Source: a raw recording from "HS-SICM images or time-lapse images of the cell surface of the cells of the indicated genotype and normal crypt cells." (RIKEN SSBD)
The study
The authors use high-speed scanning ion conductance microscopy (HS-SICM) to map surface height of living cells from normal mouse intestinal crypts, mouse intestinal tumours with different driver mutations, and human colon cancer organoids with or without TGF-β.

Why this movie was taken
It is the AKP recording (ApcΔ716 KrasG12D Trp53R270H) in a set with one recording per condition, apparently made to compare surface form and movement between genotypes (inferred). It shows the surface, probably apical, of live organoid-derived cells; no stimulus is recorded. A glass nanopipette scans without contact or labels. Single top-down panel; colour is relative height, dark brown low through gold to white high (usual convention; no colour bar). 29 frames, listed as 17.0 s apart, 0 to 476 s (7.9 min), with no printed clock. Lateral and height scales are unknown; the field is probably a membrane patch some micrometres wide. Frames are interpolated from about 50 x 50 scan points and share a fixed contrast stretch with the other mouse movies. Each appears levelled, so overall rise or fall is not shown. Frames are not aligned: whole-pattern shifts may be drift. Straight vertical streaks or steps and single-point specks are probably artefacts.
Question the movie was meant to answer (inferred): what is the surface relief of live AKP cells, and does it change over minutes?

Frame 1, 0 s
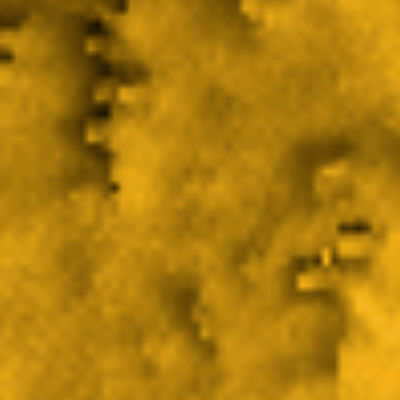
This is the surface of living tumour epithelial cells: a plasma membrane held over a cortical actomyosin mesh. Which face it is remains open. It is taken as apical, but intestinal organoids embedded in matrix turn their basal side outward (PMC6391775), so a pipette reaching intact organoids from outside would meet the basal side. On a normal apical face, bundled actin raises microvilli and ezrin ties membrane to cortex; on either face, myosin tension and membrane trafficking keep remodelling the relief. AKP cells carry three lesions: Apc truncation leaves Wnt/β-catenin signalling on, KrasG12D drives ERK and PI3K signalling that can loosen polarity and promote ruffling, and Trp53 R270H accelerated submucosal invasion of Apc-mutant mouse tumours (PMC5658682). The recording asks what surface these cells build and whether they reshape it over minutes; the nanopipette senses height through ion current, without touching the membrane.

At the start, the membrane is uneven but mostly moderate in relief, with broad, low swells and fine mottling rather than an ordered carpet of microvilli, though scan points this sparse could miss individual ones. A deep furrow drops sharply beside a raised lobe. It could be a cell-cell border or a fold within one cell; without a junction marker I can't tell. Smaller hollows lie elsewhere, one beside a high plateau. The knobs and pits alternating along the furrow may be small protrusions, or the pipette tracking a steep wall poorly. One frame cannot show movement.

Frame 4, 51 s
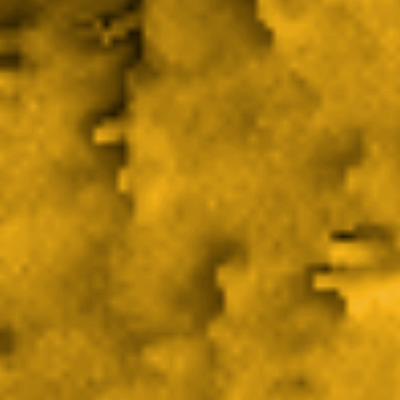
The AKP surface keeps its main architecture for 51 s while reshaping locally, as expected of a cortex whose actin turns over within tens of seconds. The deep furrow and its raised lobe persist, so they are stable folds or borders. They move sideways together with several other features, which probably reflects drift rather than migration.

Some changes go beyond that shared shift. The lobe beside the small central hollow has gained a steeper, longer edge, developing from 17 s onward; local actin assembly pushing out a fold, or the neighbouring membrane sinking under myosin tension, would both fit. The high plateau's wall also softens along its lower part after 17 s, though levelling could contribute.

Along the furrow, the row of knobs gives way to one tongue of membrane reaching across from the lobe, with a smaller bump beyond it. Both recur from 17 to 51 s, which makes real protrusions more plausible than random tracking errors, but a steep wall could mislead the pipette repeatedly.

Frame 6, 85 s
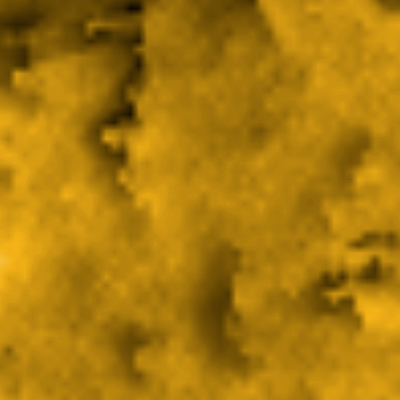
The AKP cortex is now opening a groove: from 51 to 85 s the central hollow lengthens into a continuous trough along the neighbouring lobe. The two halves behave differently. The upper reach is already almost as deep at 51 s, and its wall steepens at 68 s mainly because the lobe's rim rises; by 85 s that rim has dropped again while the lower reach has sunk well below its 68 s level. So the edge seems to be pushed up first and the membrane beside it drawn down afterwards. Brief actin assembly under the rim followed by local myosin contraction is my guess; uptake of membrane is also possible, and levelling limits any claim about absolute height. A smaller hollow toward the same end of the patch deepens in parallel.

Beside the high ridge, a blunt tongue of membrane narrows to a point by 68 s and is a thin remnant by 85 s, while the gap behind it deepens irregularly. This looks like a protrusion losing actin support, though the pipette may track such steep walls poorly.

The furrow holds its place, and its tongue tapers by 68 s but persists. The trough's edge shifts more than the upper furrow wall, so uniform drift alone does not explain the reshaping.

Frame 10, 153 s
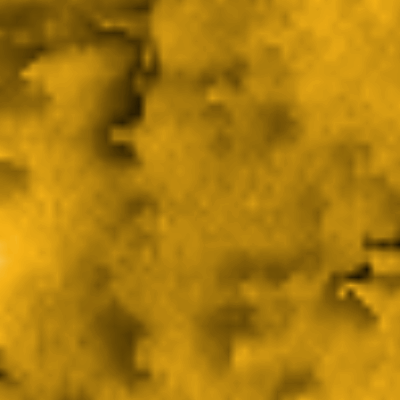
The AKP cortex now undoes part of the groove it opened. The trough stays long and steep-walled to 102 s, breaks up from its upper end by 119 s, and by 136 s the upper half is shallow. The lower half does not close: at 153 s it is still a distinct trough of roughly three quarters its 102 s depth beside a short raised edge. The upper half therefore opened and closed within about two minutes, which fits a local contraction that relaxes as actin rebuilds the cortex, although that is my guess; the surviving half shows that neighbouring stretches of one fold can relax separately. A ruffle folding over would also hide a groove; KRAS-driven macropinocytosis does this in other cells, but no uptake is visible here.

The smaller hollow widens and deepens to 119 s and persists as the trough's upper half fills, so indentation is local and not synchronous. The furrow and its tongue persist, while its bumpy lower stretch flattens by 119 s. Shallow dips roughen the plateau beside it from 136 s.

A pointed tongue by the high ridge is clear again at 119 and 136 s, so my earlier reading of a failing protrusion was premature: it may regrow, or be tracked inconsistently.

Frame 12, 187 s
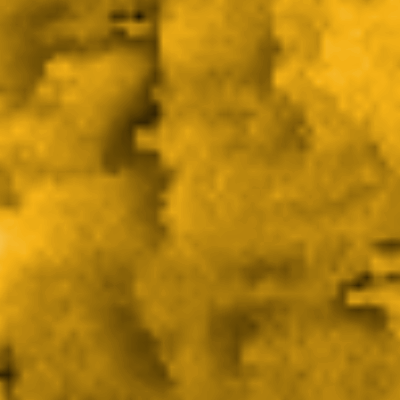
The AKP cortex is now re-extending the furrow. Below the persistent tongue, an isolated dip at 153 s lengthens at 170 s and joins a continuous trough with a knobbly wall by 187 s. This is the bumpy stretch that had flattened by 119 s, so a fold apparently re-forms along the same line. Membrane there is probably predisposed to bend, perhaps by a lasting actomyosin cable or a buried cell border; renewed myosin tension pulling it down is my guess.

The plateau farther from the furrow also gains a sharper edge, as membrane beside it dips at 170 s and the step changes course by 187 s. That suggests a second reshaping site, though its straightest part could be a scan artefact. The elongated hollow in the lower patch lengthens too.

The furrow and tongue shift together, about twice as far as features on the opposite side, so drift alone is an incomplete explanation; uneven scanning or real cortical movement could contribute. The tongue's survival favours a stable protrusion.

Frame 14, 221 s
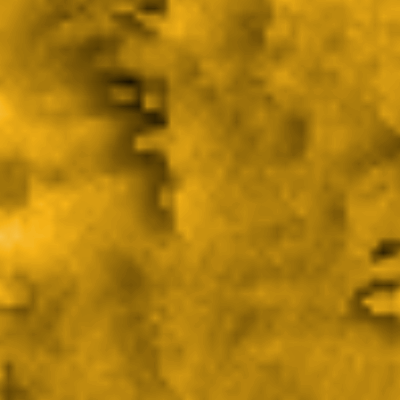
The AKP cortex is smoothing much of its relief while the furrow keeps remodelling. From 187 to 204 s the surface changes more than in any other single scan interval. The elongated hollow in the lower patch shallows sharply, and so does the trough beside it, the surviving lower half of the earlier groove; both are only faint dips at 221 s. That half of the groove thus outlasted the upper half by about a minute, perhaps as myosin tension relaxed and actin refilled the cortex stretch by stretch. The far plateau also loses its contrast and sharp step, though levelling could exaggerate that.

Along the furrow, the straight upper wall becomes scalloped at 204 s and a knob appears above the persistent tongue. By 221 s, membrane of intermediate height spans part of the upper furrow, while the end of the opposite lobe has sunk and a second knob stands inside a deep, narrow moat. Short actin-supported protrusions into the cleft are plausible, but the second knob is only a few scan points wide and seen once, so poor pipette tracking remains possible. The reopened stretch below the tongue persists, supporting a recurrent fold line. On the opposite lobe, a short raised bar appears at the patch margin, probably carried into view as the whole surface shifts steadily that way.

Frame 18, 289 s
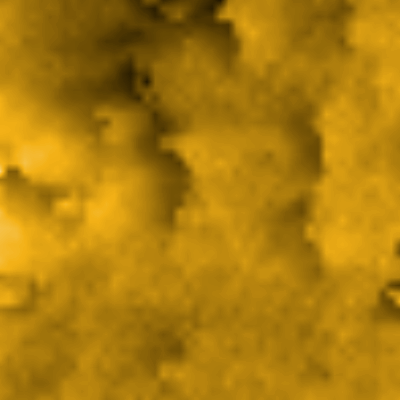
The AKP cortex is rebuilding relief, so the smoothing at 221 s was only a pause. The far plateau's edge returns from 238 s, becomes scalloped by 272 s and is a long step with troughs beneath it at 289 s. Like the recurrent furrow stretch, this fold re-forms near its earlier line, probably where cortical actomyosin or a buried border keeps membrane prone to bend.

The furrow is losing its small protrusions. The knob in the moat recurs to 272 s while shrinking, making a real protrusion likelier than I suggested; it and its neighbour are nearly gone by 289 s, and the tongue is a stub. Failing actin support would fit. Beside the upper furrow, a new trough opens at 272 s; by 289 s the former wall has sunk and the high edge lies farther out. Local contraction is my guess, though levelling may exaggerate this last step.

On the opposite lobe, a broad hollow narrows into a cleft by 272 s beneath a rising swell, showing that folding is not confined to the furrow.

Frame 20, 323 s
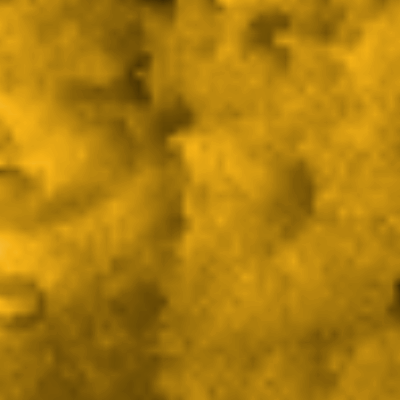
The AKP cortex is closing the folds it had just opened and lowering membrane elsewhere. The far plateau's long step breaks at 306 s, when a pointed tongue of membrane reaches across its trough; by 323 s the tongue is gone and only one isolated hollow remains. A brief actin-driven protrusion bridging the fold is my guess, but it was seen once on a steep wall. This site has now formed, lost, rebuilt and largely lost its step, fitting a weak line that folds repeatedly.

Membrane beside the upper furrow regains height from 306 s, so the wall's sinking at 289 s was reversible, with a separate hollow left by 323 s. The stub of the furrow's tongue persists, so I was too quick to suggest it was failing.

On the opposite lobe, the cleft lengthens into a shallow diagonal trough and loses its neighbouring knob. Below, a broad depression deepens roughly in line with the furrow, perhaps through spreading cortical tension, though levelling could contribute.

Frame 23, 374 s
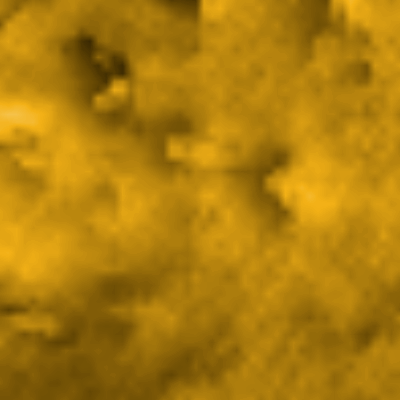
The AKP cortex is now moving its sharp relief to new sites. The largest move is at the upper furrow. Its steep wall had kept its place until 323 s; at 340 s membrane stands level across the former cleft, and an irregular pit lies about a seventh of the field width farther into the opposite lobe, against the steady shift of the whole surface. Membrane may have extended across the cleft within one scan, or one fold may have closed as another opened; 17 s between scans cannot separate these. The pit deepens to 374 s, and a small knob stands in it in all three scans, which favours a real protrusion, although steep walls may distort its shape.

Below the persistent tongue, the furrow's wall is still stepped at 340 s but has largely flattened by 357 s, leaving the tongue as a blunt projection.

The far plateau rebuilds its edge and advances: its rim rises beside the hollow at 340 s, juts out as a point by 357 s, and is a broader high wedge at 374 s. From 323 to 357 s this edge moves about a tenth of the field width toward the furrow relative to the surrounding surface, its steep side leading. That resembles a short ruffle more than a fold reopening on a fixed line. Local actin assembly is my guess, perhaps with myosin pulling the hollow inward. On the opposite lobe, the diagonal trough fades.

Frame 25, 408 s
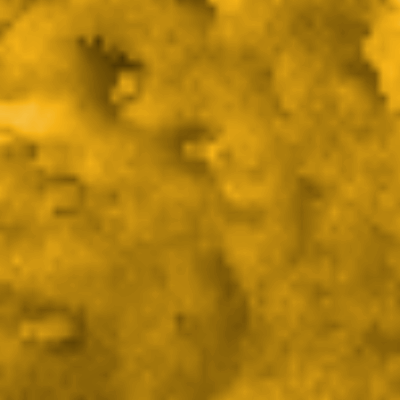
The AKP cortex now dismantles its newest protrusion and flattens. The far plateau's wedge, built over several scans, is gone by 391 s together with its hollow, leaving only a faint groove. Across the central part of the surface, followed with its shared shift, relief falls by about a fifth from 374 to 408 s, so the loss is wider than the wedge. Loss within about one scan, after slower growth, would fit abrupt failure of actin support or release of local myosin tension; both are guesses, and levelling could exaggerate the drop.

Below the persistent tongue, a small dip at 391 s lengthens into a curved trough by 408 s. Allowing for the shared shift, this trough lies about a tenth of the field width farther toward the far plateau than the furrow's earlier line, so it is a displaced or new fold rather than an exact return. The pit and its knob also survive, supporting a real protrusion, but the pit's comb-like rim is probably poor pipette tracking.

Beyond the far plateau, high membrane at the patch margin extends downward by 391 s and keeps a steep edge. Most features shift the opposite way from what would carry it into view, so simple sideways drift explains this poorly. On the opposite lobe, a short raised bar persists as a groove develops around its end.

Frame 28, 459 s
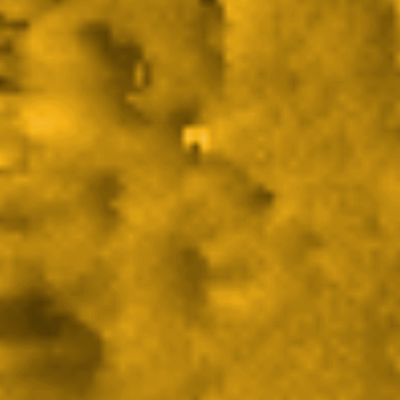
The AKP cortex is now sinking a broad area of membrane on the opposite lobe. The groove around the short raised bar closes into a ring by 425 s, widens at 442 s and becomes a deep basin by 459 s, with the bar almost submerged. This stepwise spread from groove to basin fits local actomyosin contraction, or weakening cortical support; both are guesses, and uptake of membrane is not shown.

Along the furrow, the curved trough of 408 s is gone by 425 s while a new one opens just below the tongue, joins its base by 442 s and shrinks to a pit by 459 s. Its steep wall moves toward the far plateau about three times as fast as the surface as a whole shifts, so this edge is travelling rather than staying on a fixed line. Farther down, a separate hollow with a raised ridge beside it appears at 459 s. The tongue shortens, then shows as a high, notched cap; the square outline, seen once, suggests imperfect tracking of a steep wall more than growth. The pit's knob divides at 442 s and is only a thin strip at 459 s, too narrow to say whether it is failing.

The high membrane beyond the far plateau retreats out of view as nearby features shift the same way, so drift now explains its movement better than I suggested.

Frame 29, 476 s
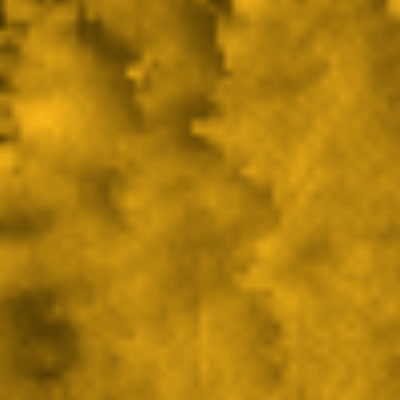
The AKP cortex ends the recording by extending a fold below the tongue. The small pit of 459 s gives way to a stepped trough running diagonally down from the tongue, and further down the patch raised knobs and a new groove carry the edge on. Allowing for the shared shift, the upper part of this edge lies about an eighth of the field width farther from the opposite lobe than the line that folded at 187 s. That weakens the case for one fixed, predisposed line. A buried cell border that moved, an edge that travels over the surface, or a new fold starting from the same stable tongue would all fit. Meanwhile, the separate hollow and raised ridge beside this line fade within one scan.

The tongue is again a low point joined to its lobe, and the pit's knob joins the pit's wall. On the opposite lobe, the basin stops spreading and its rim moves inward around a small bump, perhaps as cortical tension eases.

Over eight minutes, then, this surface keeps a few persistent landmarks while smaller folds come, go and sometimes travel within one to several scans. The whole pattern also shifted steadily by about a quarter of the field width, which may be drift or slow cell movement. Without labels, the forces remain inferred.

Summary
The AKP tumour cell surface is a plasma membrane held over a cortical actomyosin mesh, where actin assembly, myosin tension and membrane trafficking probably set the relief. Over eight minutes the whole pattern shifted steadily by about a quarter of the field width, as drift or slow cell movement. Within it a few landmarks lasted, chiefly a furrow and a tongue of membrane reaching into it, while smaller folds came and went. A groove opened beside a lobe by 85 s; its upper half was shallow by 136 s, but its lower half lasted to 187 s. The furrow's stretch below the tongue flattened by 119 s, re-formed on the same line by 187 s and flattened again by 357 s; the folds that formed there from 408 s lay farther toward the far plateau. Between 323 and 340 s the upper furrow's cleft closed and a pit lay about a seventh of the field width away. The far plateau's edge was rebuilt by 289 s, advanced toward the furrow as a wedge to 374 s and was gone by 391 s, as the central surface flattened. On the opposite lobe, a groove around a raised bar widened into a basin between 408 and 459 s. Most changes were local and not synchronous, as separately controlled cortical patches would produce, but no force or molecule was measured.

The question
The movie answers it partly. These AKP cells show broad swells cut by steep furrows, hollows and short protrusions, with no ordered microvillar carpet resolved (0 s). Scan points this sparse could miss single microvilli, although the AKT recording of the same set resolves many short, finger-like projections with a similar grid. Whether this face is apical is not established. The relief does change over minutes: the groove of 85 s, the plateau edge of 289 s, the wedge of 374 s and the basin of 459 s succeed one another at different sites. After the shared shift is removed, these openings and closings remain. Without scales, absolute heights and fold depths stay unknown, and levelling hides overall rise or fall. Nothing here shows that reshaping is specific to AKP: after alignment, successive scans resemble each other more in AKP (mean correlation 0.81) than in the normal crypt (0.72) or A recordings (0.76), though scan intervals and noise differ and there is one recording of each.

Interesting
1. The furrow refolded on nearly the same line at 187 s, but from 408 s folds below the tongue lay about a tenth of the field width or more away, and their wall kept moving. A buried cell border or actomyosin cable could guide the early refolding; the later edge may be a moving border or a separate fold. I am fairly sure of the displacement, unsure of the cause. HS-SICM with labelled actin, myosin and ZO-1 would test it.

2. The plateau edge advanced about a tenth of the field width in 34 s against the surface's shift, steep side leading, then vanished within one scan. It may be a short ruffle that grows by actin assembly and collapses abruptly. Steep sides here mostly face one way; the normal crypt recording leans the opposite way, so a fixed pipette bias is unlikely to be the whole cause. Confidence is low: this was one event, and levelling may exaggerate the loss. Faster scans with an actin reporter, with and without Arp2/3 or ROCK inhibition, could separate protrusion collapse from tension release.

3. The tongue stays recognisable, though its shape changes, while neighbouring folds turn over. It may have a more stable core, such as bundled actin tied to membrane by ezrin. I am fairly sure it persists, unsure of its shape on such a steep wall. Scanning at a second angle, then staining the same site for actin and phospho-ezrin, would test this.

